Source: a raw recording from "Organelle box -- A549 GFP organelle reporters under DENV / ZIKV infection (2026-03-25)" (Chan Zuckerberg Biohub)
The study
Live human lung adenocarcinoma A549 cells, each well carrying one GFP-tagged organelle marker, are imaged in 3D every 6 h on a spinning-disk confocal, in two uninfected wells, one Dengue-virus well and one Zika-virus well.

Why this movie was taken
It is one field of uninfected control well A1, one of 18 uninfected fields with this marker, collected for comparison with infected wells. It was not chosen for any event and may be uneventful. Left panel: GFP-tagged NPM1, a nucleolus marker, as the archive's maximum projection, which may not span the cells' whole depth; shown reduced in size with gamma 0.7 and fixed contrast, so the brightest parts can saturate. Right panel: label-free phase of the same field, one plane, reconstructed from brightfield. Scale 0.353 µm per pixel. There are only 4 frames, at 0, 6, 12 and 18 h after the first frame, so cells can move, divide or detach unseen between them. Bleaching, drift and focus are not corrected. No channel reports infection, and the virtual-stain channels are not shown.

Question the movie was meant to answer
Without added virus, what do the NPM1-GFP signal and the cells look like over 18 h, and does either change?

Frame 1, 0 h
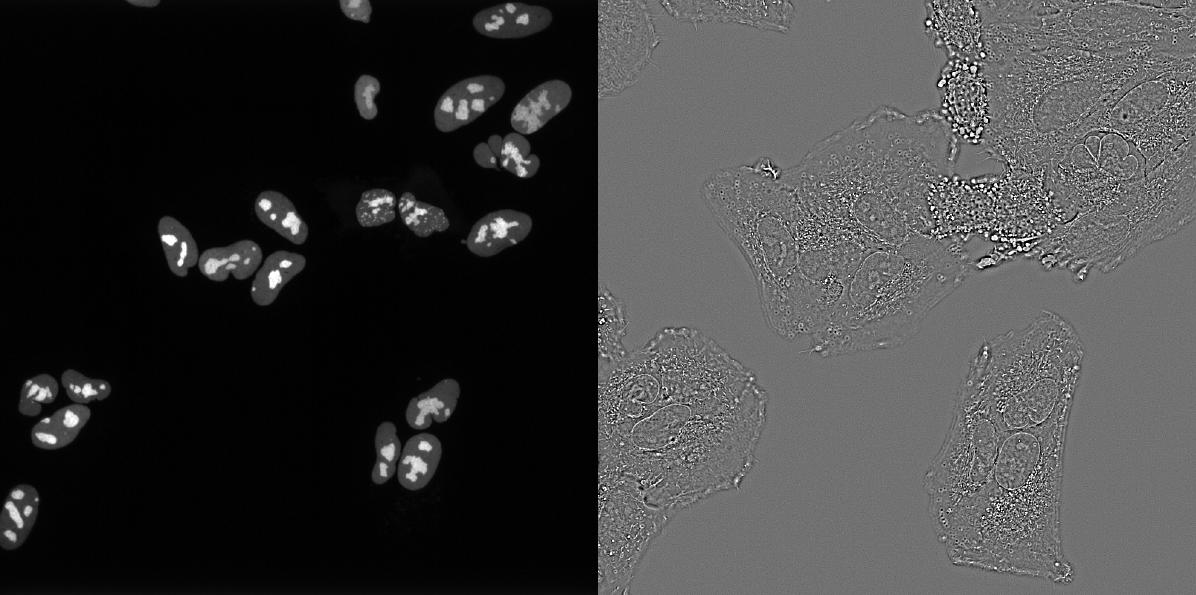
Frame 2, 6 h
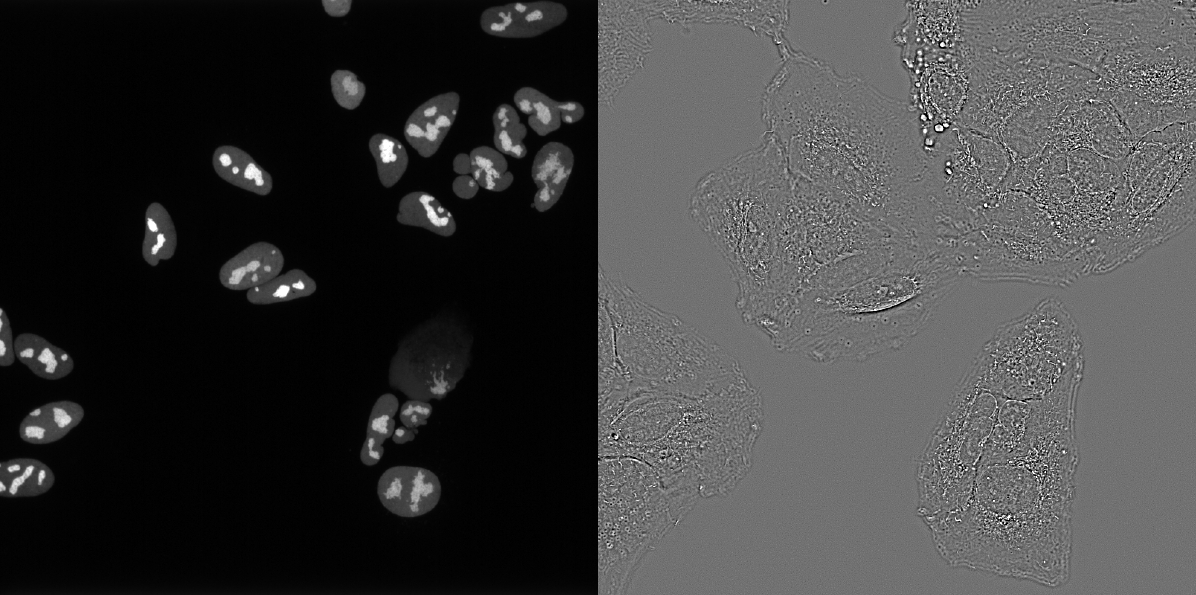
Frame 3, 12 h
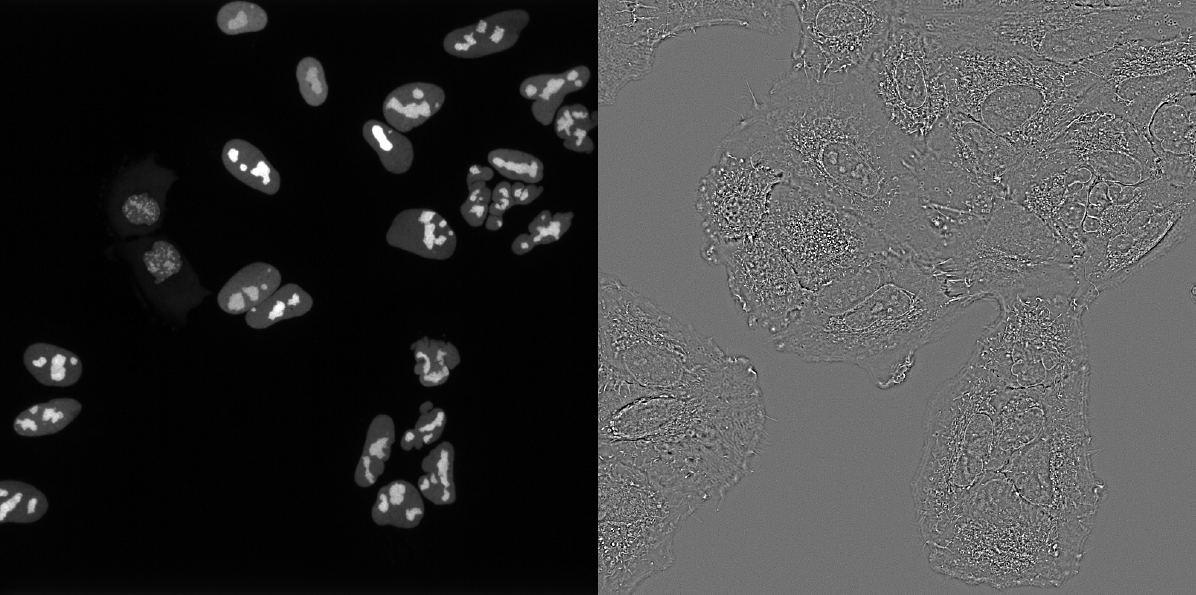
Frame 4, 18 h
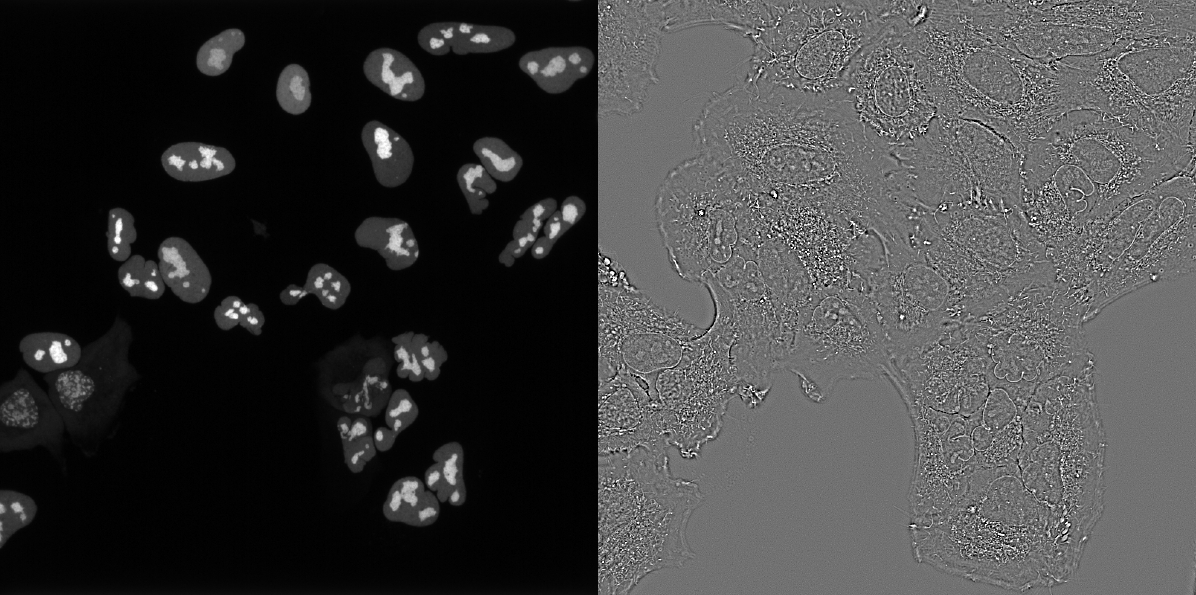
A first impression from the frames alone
A cell without nuclear NPM1 may rebuild its nucleus lobe by lobe, leaving a lasting petal-like outline. Seen: the 6 h cell has no distinct nuclear compartment. Near its place at 12 h lies a nucleus with many rounded marginal lobes and curved, strand-like nucleoli; at 18 h it is still scalloped, but its nucleoli are more compact. The second dispersed cell at 18 h has faint lobes above cytoplasmic level beside branched NPM1, which could be an intermediate stage. Inference: separate chromosome groups may enclose and import NPM1 individually, like karyomeres, then join, while branched NPM1 rounds up into nucleoli. The order is assembled from two lineages, so it is a hypothesis. Recovery to nuclear NPM1 would mean the dispersal is survivable.

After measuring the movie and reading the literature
One cell probably regains nuclear NPM1; scalloping unexplained
In one uninfected lung-cancer cell, a nucleolar protein was spread through the whole cell at 6 h, and by 12 h the same place held a single scalloped nucleus containing it, so one cell out of one followed probably recovered, but nothing shows that its nucleus was rebuilt lobe by lobe.

First, what is missing. The claim needs a film of the nucleus re-forming, a chromatin or envelope marker, and 3D separation of lobes. None exists here, and only one dispersed cell has a later frame.

Seen: at 6 h one cell has NPM1 through its spread body, graded from grey 35 to 16, with a branched cluster and no clear nuclear edge. At 12 h the same place holds a scalloped nucleus with curved strands; at 18 h it is still scalloped with compact nucleoli, and phase shows the same outline. A second dispersed cell in the last frame has dim lobes above cytoplasmic level.

Inferred: the island's 3, 4, 5 and 6 bodies fit each founder dividing once, and GFP sums and areas fit this better than the dispersed cell itself dividing. The dispersed cell would then be a new daughter that recovered by 12 h. Recovery is about 65 % likely, resting on 1 of 1 followable cell, so survival is shown for 12 h at most.

Measurements against me: in 9 of 9 ordinary early-G1 pairs, chosen by eye, the two nuclei match within 2.6-fold in nucleus/cytoplasm ratio, while the two island pairs differ 7- and 9-fold. The presumed sisters are therefore abnormal or are not sisters. Of two ordinary pairs checked by position, one is followed by lobed nuclei and one by smooth ones. The scalloped nucleus is also at the strong end: 23 of 405 bodies, itself included, have 8 or more notches. I cannot say its shape is simply ordinary.

Lobe-by-lobe rebuilding is not supported. Its intermediate comes from another lineage, and the scalloped nucleus stays one body at all thresholds in a test that does split detached lobes and drawn walls of about 1-2 px. Thinner or overlapping walls could be hidden by the maximum projection, and the deciding hours were not filmed. Five or more notches occur in 75 of 405 bodies, some merged, so scalloping does not mark past dispersal.

Could the projection have made this? It can merge lobes, hide a dim nucleus inside bright cytoplasm, and distort sums. It cannot easily make the scalloped edge, which phase shows too, or the spread of NPM1 across a whole cell.

Best explanation: late or failed envelope closure, or rupture, soon after division, then recovery (about 50 %; cause untested). The nearest opened paper is PMC4962089, rupture and recovery in lamin-deficient cells; PMC13672370 covers lobulation after mitotic exit. What remains is one A549 cell with an importing presumed sister, not found in ten searches. No other movie of five repeats the sequence.

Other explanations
Probabilities are exclusive and sum to 100 with the 50 % above.
1. Lobe-by-lobe rebuilding (finder): 8 %. For: dim lobes in the second dispersed cell; the scalloped nucleus is at the strong end (23 of 405 segmented bodies, itself included, have 8 or more notches). Against: stages joined from two lineages; no lobes at 6 h; one continuous body at 12 and 18 h in a test that splits real separate lobes. The deciding minutes were not filmed.
2. Rupture and repair in an older interphase cell: 7 %. For: known in other lines. Against: the count makes it a new daughter; no outline at 6 h.
3. Ordinary or abnormal mitosis, including slippage: 15 %. For: whole-cell NPM1 with clumps, similar cells in ZIKV_8, and the sister mismatch. Against: count, spread shape, low uneven level, no plate.
4. Scalloped nucleus is another cell: 18 %. Against: same place and boundary. Not excluded.
5. Artefact: 2 %. Phase agrees; clusters unsaturated; neighbours normal.

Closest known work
Nearest: PMC4962089 (passages opened): spontaneous nuclear ruptures in lamin A/C-deficient cells, nuclear reporter lost and regained, mean recovery half-time 54 min. Same: loss then recovery. Differs: engineered cells, NLS reporter, dense sampling. Left as new: one untreated A549 cell with NPM1-GFP, probably just divided, whose presumed sister kept nuclear NPM1.
PMC8657813 (passages opened): transient rupture and repair in HT1080 cells; no scalloped outcome in the passages read.
PMC13672370 (passages opened): mitotic slippage gives lobulated G1 nuclei by microtubule invagination; induced tetraploid RPE-1. Same: lobed shape from mitotic exit.
PMC7289584 (passages opened): review; BAF keeps membrane from entering between chromosomes, the step the finder's model needs to fail.
PMC11835388 (passages opened): PP2A-Ankle2/BAF nuclear reassembly in Drosophila; background.
PMC13258145 (passages opened): only its reference list matched; not used.
PMC4032110 (abstract only): B23/NPM1 coats mitotic chromosomes. PMC11123513 (abstract only): envelope reassembly and repair.

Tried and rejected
Saturation: none in island nuclei at any time. Bleaching or drift: island total rises 1.20 to 2.29 million units. Dispersed cell dividing into the scalloped and right-hand nuclei while the large one does not divide: needs a roughly 3-fold rise and a roughly 25 % fall, disfavoured only.
Scalloping as specific to dispersal: not supported, since 75 of 405 bodies in six movies and 41 of 277 in uninfected ones have 5 or more notches, some being touching nuclei merged by segmentation.
Corrected on rechecking: I had cited uninfected2_7 as lobed nuclei arising after an ordinary pair, but its fan-shaped nucleus was already there at 12 h. Of two main-movie early-G1 pairs judged by eye and position, the 12 h pair is followed by lobed nuclei and the 0 h pair by fairly smooth ones: 1 of 2, so ordinary division is a possible, not a proven, source.
Not runnable: lamin, H2B, NLS reporter, bleaching one lobe, minute intervals, z-stacks, 48 h fate. Only the maximum projection was available.

